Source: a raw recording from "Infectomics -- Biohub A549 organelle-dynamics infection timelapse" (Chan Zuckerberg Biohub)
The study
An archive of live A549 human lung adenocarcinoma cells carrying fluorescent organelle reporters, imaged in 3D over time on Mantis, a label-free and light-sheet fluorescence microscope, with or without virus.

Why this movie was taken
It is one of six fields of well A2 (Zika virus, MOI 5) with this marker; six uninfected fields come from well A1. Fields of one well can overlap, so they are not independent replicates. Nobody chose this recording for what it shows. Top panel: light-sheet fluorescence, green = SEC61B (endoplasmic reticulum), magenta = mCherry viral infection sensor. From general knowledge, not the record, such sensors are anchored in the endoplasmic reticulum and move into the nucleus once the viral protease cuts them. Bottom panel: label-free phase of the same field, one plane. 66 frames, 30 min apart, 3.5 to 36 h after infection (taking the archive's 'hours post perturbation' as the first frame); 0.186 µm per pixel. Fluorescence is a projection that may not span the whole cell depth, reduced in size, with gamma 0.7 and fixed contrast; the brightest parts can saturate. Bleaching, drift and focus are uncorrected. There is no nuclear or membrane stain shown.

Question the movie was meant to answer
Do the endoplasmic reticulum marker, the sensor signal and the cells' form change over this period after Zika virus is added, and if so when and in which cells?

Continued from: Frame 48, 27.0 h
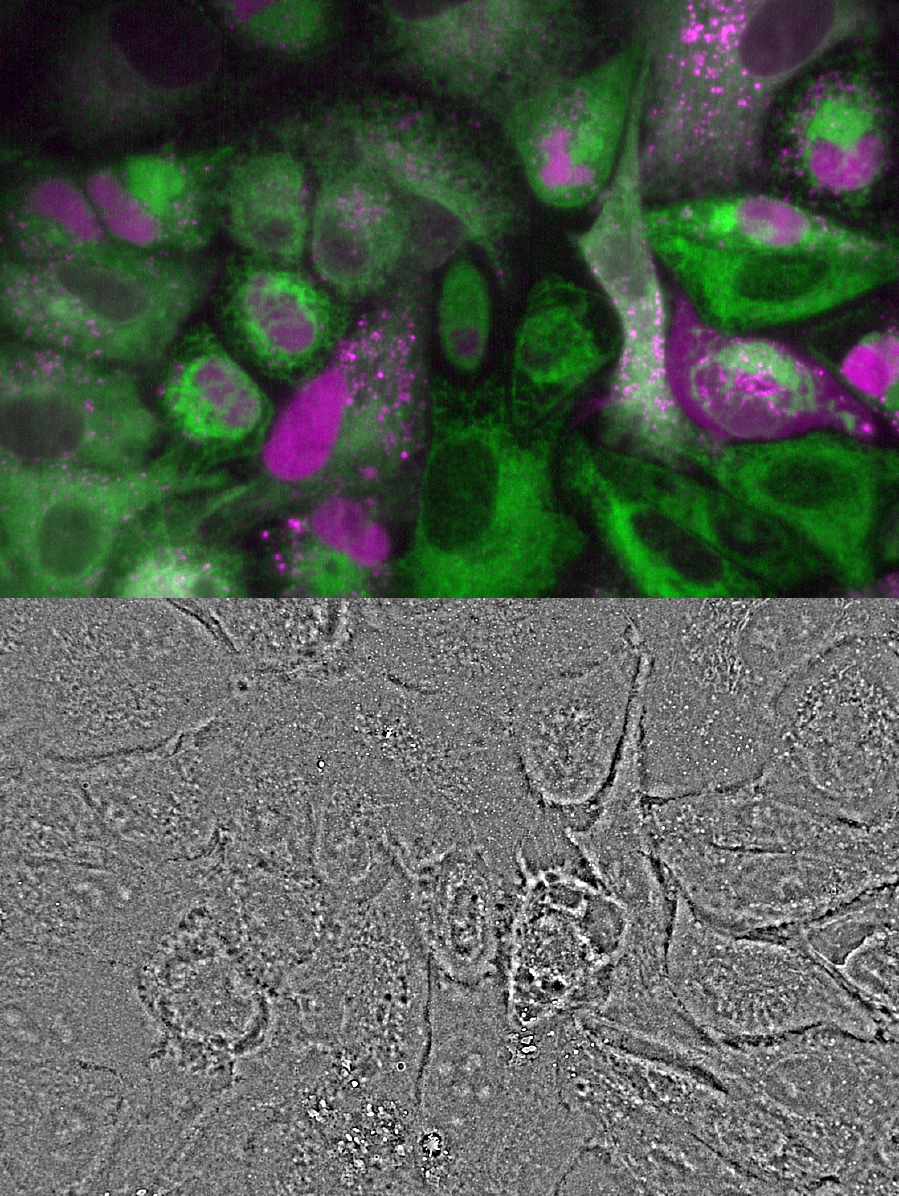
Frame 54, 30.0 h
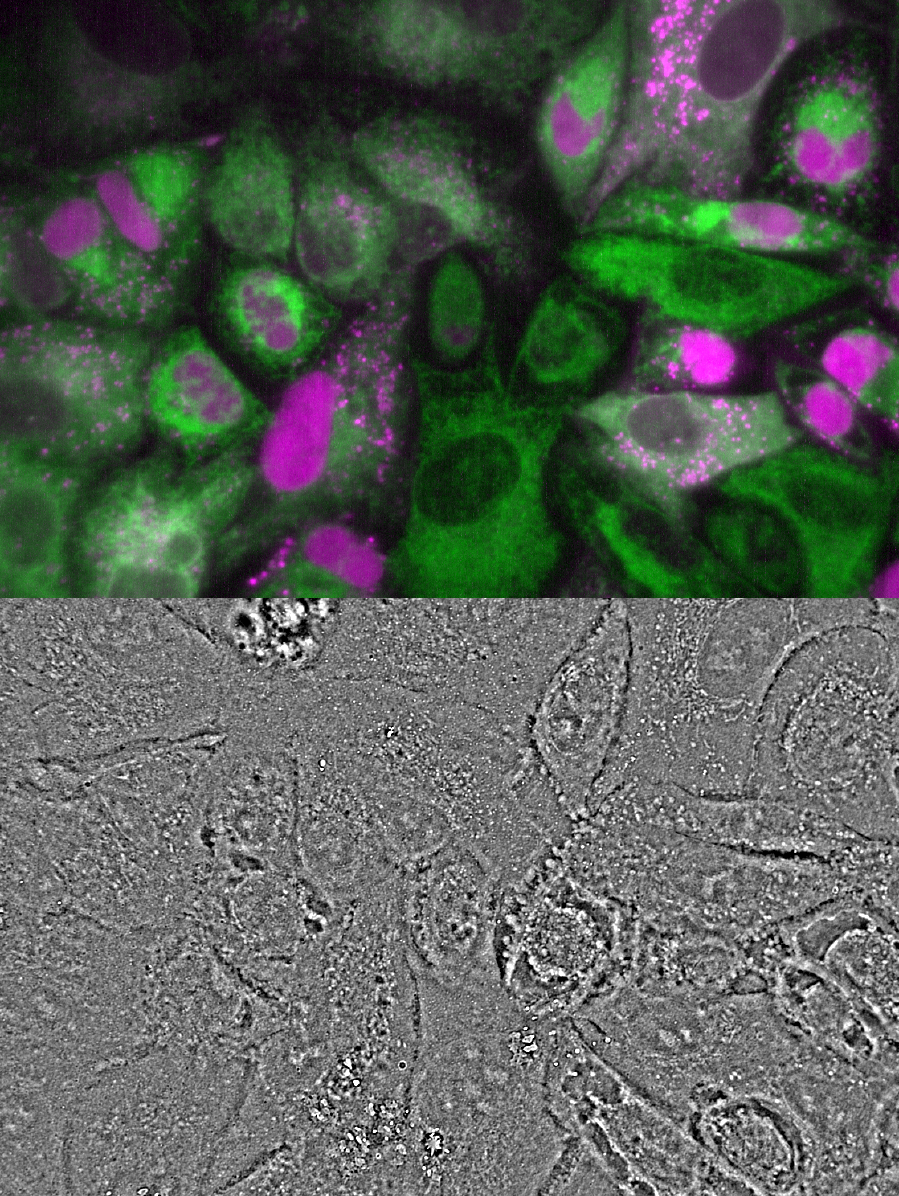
The brightest reporter cell was dividing, not suffering the nuclear rupture I left open at 27.0 h. It compacts by 28.0 h with mCherry throughout, and two daughters are present by 28.5 h. Both nuclei refill from 29.5 h, as expected once new envelopes restore nuclear import. Reporter-positive cells therefore still divide at 28 h.

Its puncta-bearing neighbour carries its nucleus downward, draws in its thin tail and broadens, staying only faintly tinted.

ER masses still deform nuclei: the upper bilobed nucleus becomes a crescent around one as its cell tapers. In the left-hand pair, a dense patch now abuts the left nucleus too, reviving the idea that both carry replication compartments, and the open-mesh pair's nuclei stay furrowed.

At the top edge, the dimming reporter cell has lost nearly all its mCherry by 28.0 h, a blebbing body is there by 29.0 h and broken fragments by 29.5–30.0 h. Sensor loss before blebbing fits death with early leakage, though movement out of view or focus could add to it. The deteriorating sensor-poor cell regains an ER-rimmed nucleus, so early death looks less likely there.

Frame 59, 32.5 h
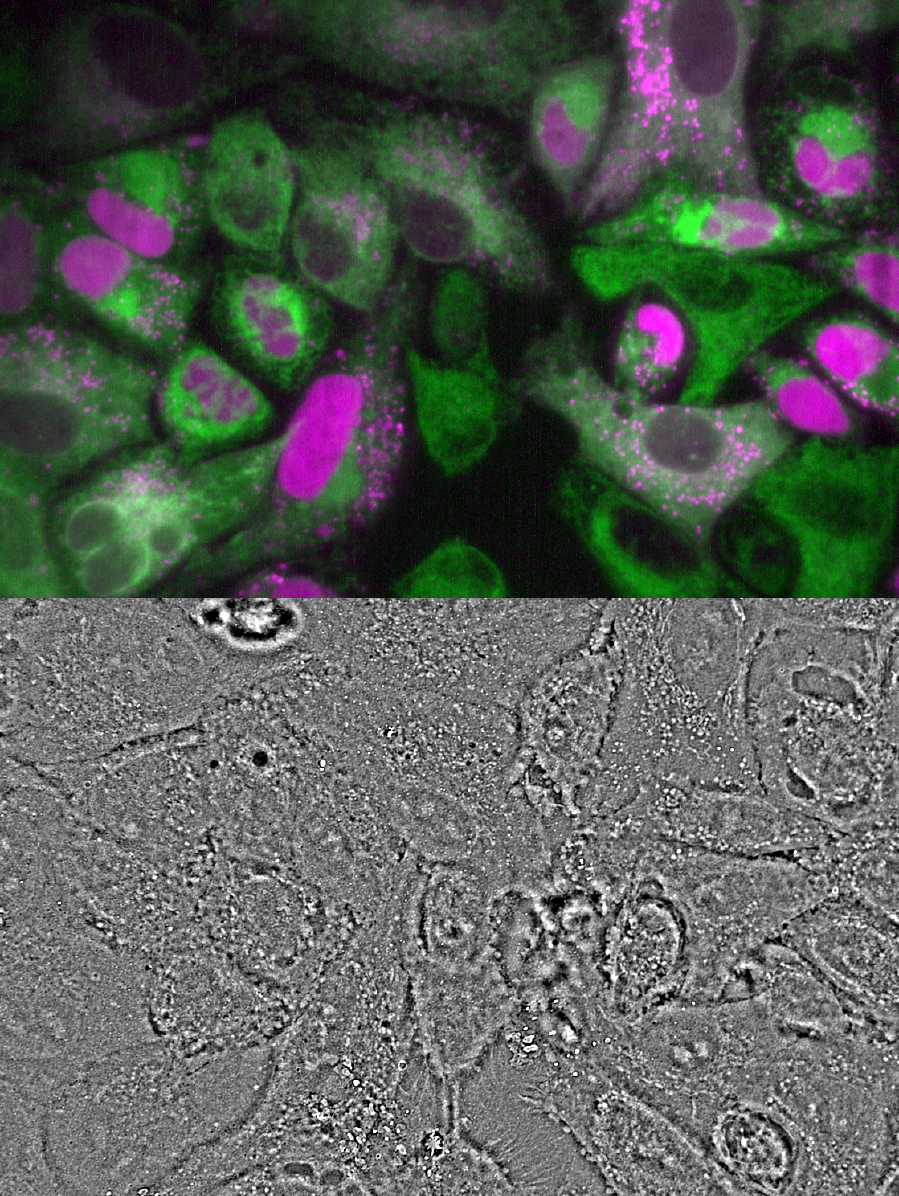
Death and division now happen side by side in SEC61B-rich cells that carry too little sensor to reveal infection. The deteriorating cell beside the column cell shrinks by 31.5 h, then loses nearly all SEC61B signal by 32.0 h as phase shows it breaking into blebs, so my suggestion that its recovered nuclear rim made death less likely was wrong. Below it, the broad cell loses its nuclear outline and turns mottled at 31.5 h. Two daughters replace it by 32.0 h, still joined by a thin strand, probably an intercellular bridge.

The puncta-bearing cell pushes an ER-containing arm into the dead cell's space, its nucleus still only faintly tinted.

In reporter-positive cells, nuclear deformation advances. One daughter of the 28 h division bends its bright nucleus into a crescent around ER and puncta within about three hours, its outline shrinking from roughly 120 to 80–95 µm², while its sister's nucleus stays a smooth oval. The slender cell above has its nucleus notched by a dense ER mass. These fit replication compartments pressing inward, and being rebuilt soon after mitosis. A left-edge nucleus comes into view already weakly tinted, so it does not show new protease activity.

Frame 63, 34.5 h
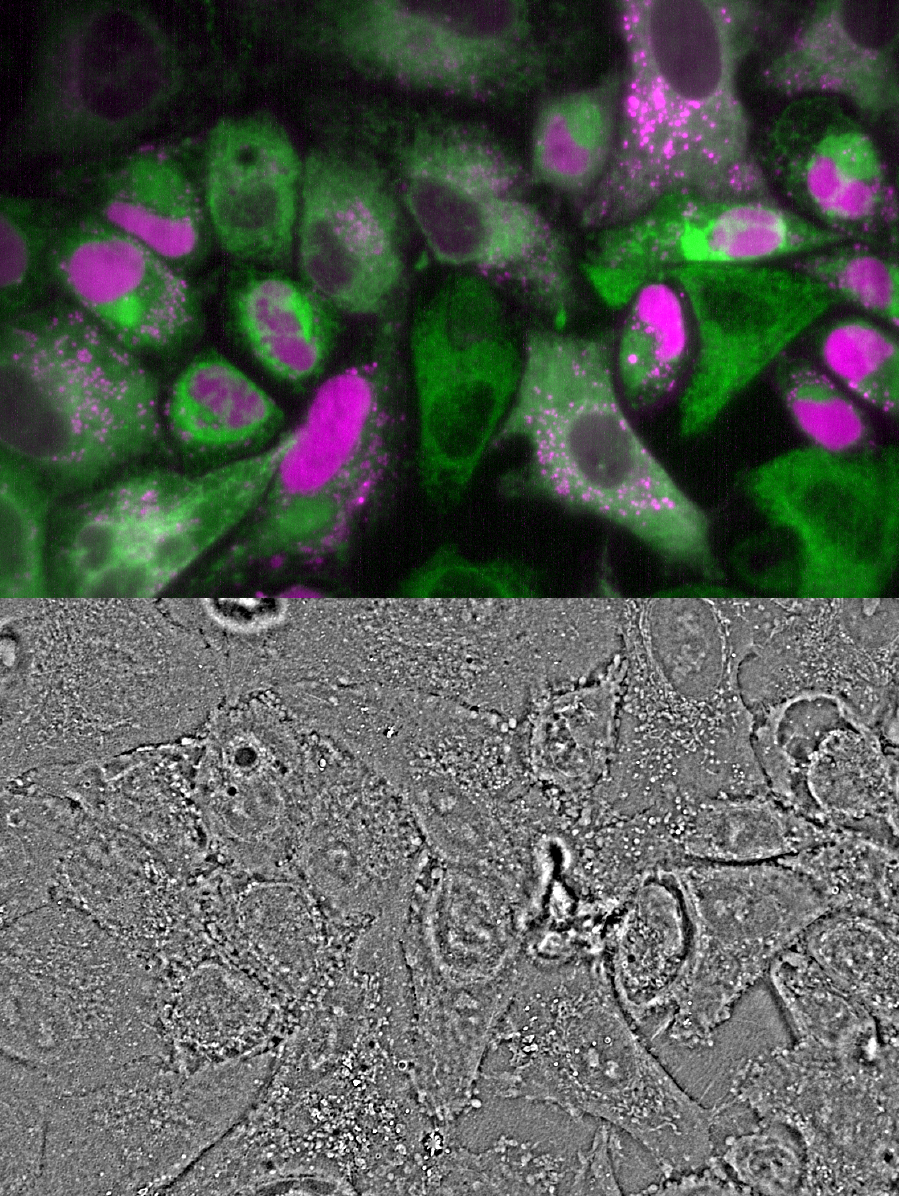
The puncta-bearing cell completes the move begun by its arm. It pulls off its right-hand neighbours, carries its nucleus toward the column cells, and by 34.5 h trails a tapered tail. Its nucleus stays only faintly tinted, so sensor-rich cells still differ in response late in the movie.

The ER masses strengthen in reporter-positive cells. In the left-hand pair, the lower nucleus now abuts a compact patch while the upper one flattens beneath another, as if both were pressed by replication compartments. Even the flat low-SEC61B cell has a distinct ER patch beside its filled nucleus, which nevertheless stays a smooth oval. At the right, the sister of the crescent-nucleus cell gains ER and puncta on one side, so both daughters of the 28 h division may be rebuilding these masses. The crescent-nucleus cell keeps its ER mass, but its puncta become fewer and larger, perhaps by fusion.

The upper SEC61B-rich daughter regains a nuclear rim by 33.5 h and spreads, its bridge no longer distinct. A dark-nucleus, sensor-poor cell vanishes from beside the gap by 33.0 h, through retraction or detachment; which one was not captured.

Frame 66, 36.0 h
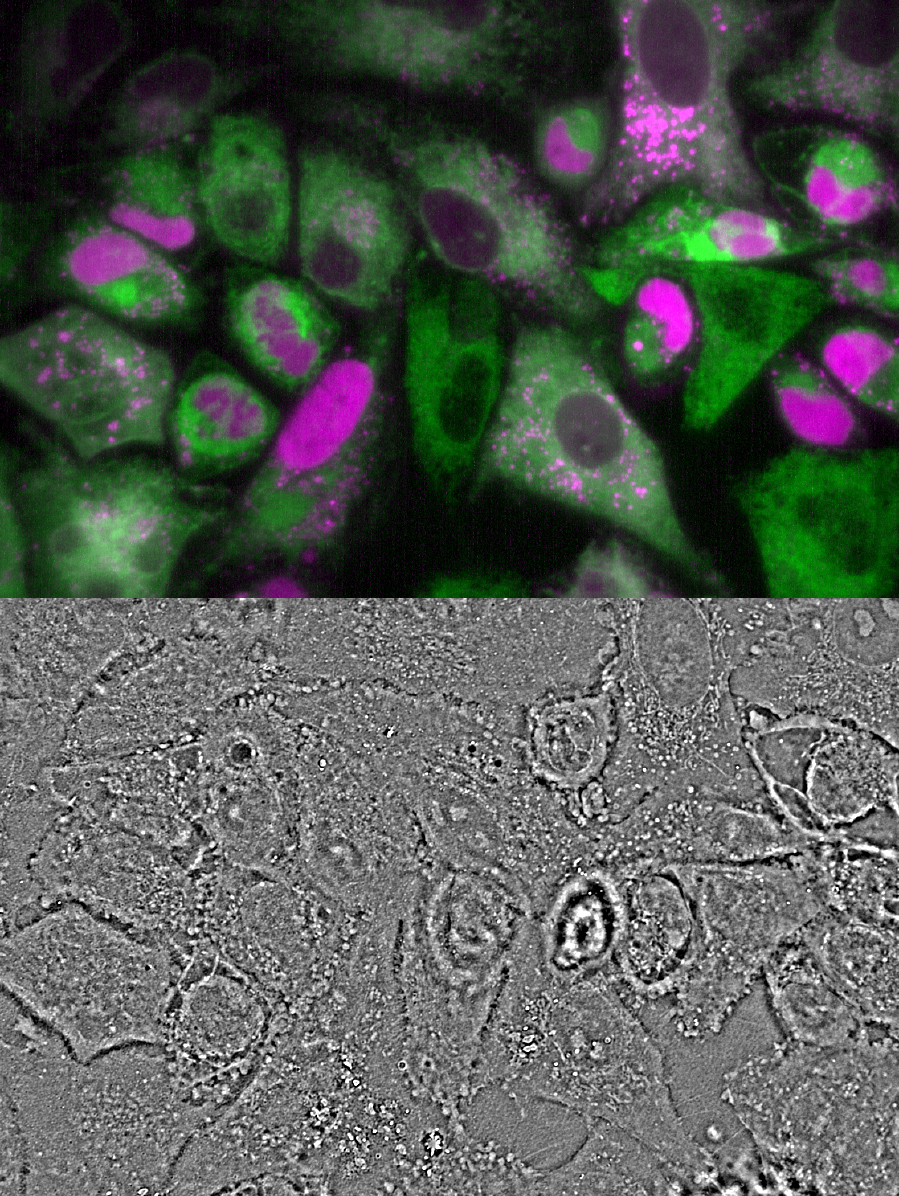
Division continues to the end of the movie while ER masses keep deforming reporter-positive nuclei. The faint upper-left cell contracts by 35.0 h, its ER clearing around a dark centre, and by 36.0 h two weakly tinted nuclei lie there, probably daughters. The left-hand punctate cell pulls into a polygon and loses its distinct nucleus between 35.5 and 36.0 h as its ER turns mottled. That fits mitotic entry, but no division is seen. Below it, a cell withdraws its long arm by 35.5 h, then partly respreads.

In the left-hand pair, the lower nucleus flattens over its ER patch, and the compact nucleus keeps its crescent, as expected if replication compartments persist. The uppermost sensor-rich cell gathers its puncta but keeps a dark nucleus.

Protease-like signal, first convincing from about 14 h, therefore remains uneven at 36 h. Two uninfected fields over the same hours keep puncta and faint nuclear tints but lack this rise in filled nuclei and, in the frames compared, the dense ER masses, so the pairing points to infection. Their cells also move and divide, so motility and compaction do not. Viral staining is still needed.

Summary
Zika depends on ER membrane: in other work, its polyprotein is cut there by NS2B-NS3 and its RNA is copied in ER-derived pockets. At 3.5 h these A549 cells had a fine, open SEC61B mesh, and the sensor was mostly in cytoplasmic puncta. Through 12 h they crawled, reshaped and divided without convincing protease activity. From about 14 h, nuclei began filling with mCherry, first at the right edge, then in more cells by 17–20 h. ER gathered against the first filled nucleus and notched it by 14.5 h. In many filling cells the ER then condensed into a bright mass, and several nuclei became notched, furrowed, bilobed or crescent-shaped by 27–36 h. Probable replication compartments could press on nuclei this way; in other work most Zika-infected cells have such a mass beside a bean-shaped nucleus by 24 h [PMC8699624]. No viral RNA or protein was seen here. Reporter-positive cells still divided at 21–22.5 h and about 28 h, and their daughters' nuclei refilled. One sensor-positive cell lost its mCherry by 28 h and probably died by 29–30 h; one sensor-poor cell died by 32 h. Responses remained uneven at 36 h.

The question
Largely yes for sensor and ER, no for whole-cell form. No nucleus is clearly filled at 3.5 or 10 h, the first convincing ones appear around 14–15.5 h, and many are filled at 27 and 36 h. Two uninfected fields, scored the same way, give at most two such nuclei at any time, against up to nine here and in a second infected field. The ER changes mainly in the same cells, with the first juxtanuclear crowding at 14–15.5 h, masses clear by 18–20.5 h and strong at 27 and 36 h; the uninfected frames compared show none. Nuclear shape often, not always, changes with them. Whole-cell spreading, rounding, compaction and division began early, occur in sensor-poor cells, and movement and division also occur in uninfected fields, so they do not mark infection. Sensor-poor cells cannot be classified, and some sensor-rich nuclei stay faint. Fields of one well are not independent, and without viral staining the infection rate remains open.

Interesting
1. Reporter-positive cells divide, and some daughters soon carry ER masses. One daughter of the 28 h division had a crescent nucleus around ER by about 31 h, while its sister's stayed oval longer. Infection may pass through mitosis and its compartments be rebuilt. I am confident about division and that daughter's identity, but only moderately about inheritance. Lineage tracking with a live chromosome marker, then staining daughters for NS3 and double-stranded RNA, would test it.

2. ER condensation and nuclear deformation may be separable. The low-SEC61B cell on the left fills its nucleus from about 17 h and has an ER patch nearby by 27 h, stronger by 33 h, yet its nucleus stays a smooth oval to 36 h. The left-hand cell's irregular nucleus also rounded out by 20 h with its ER patch still beside it. A compartment's size, position or the cell's flatness might decide. Confidence is moderate. Full 3D stacks, a nuclear lamina marker and viral staining would test it.

3. Neighbouring sensor-rich cells diverge: the uppermost one and the migrating punctate one have only dark or faint nuclei at 36 h. They may be uninfected, delayed or restricting virus, or hold sensor in puncta beyond protease reach. Puncta and faint tints alone also occur in uninfected cells, so they say little. I am confident about the difference, not its cause. Viral RNA staining, puncta colocalisation with LAMP1 and interferon-pathway inhibition would separate these.

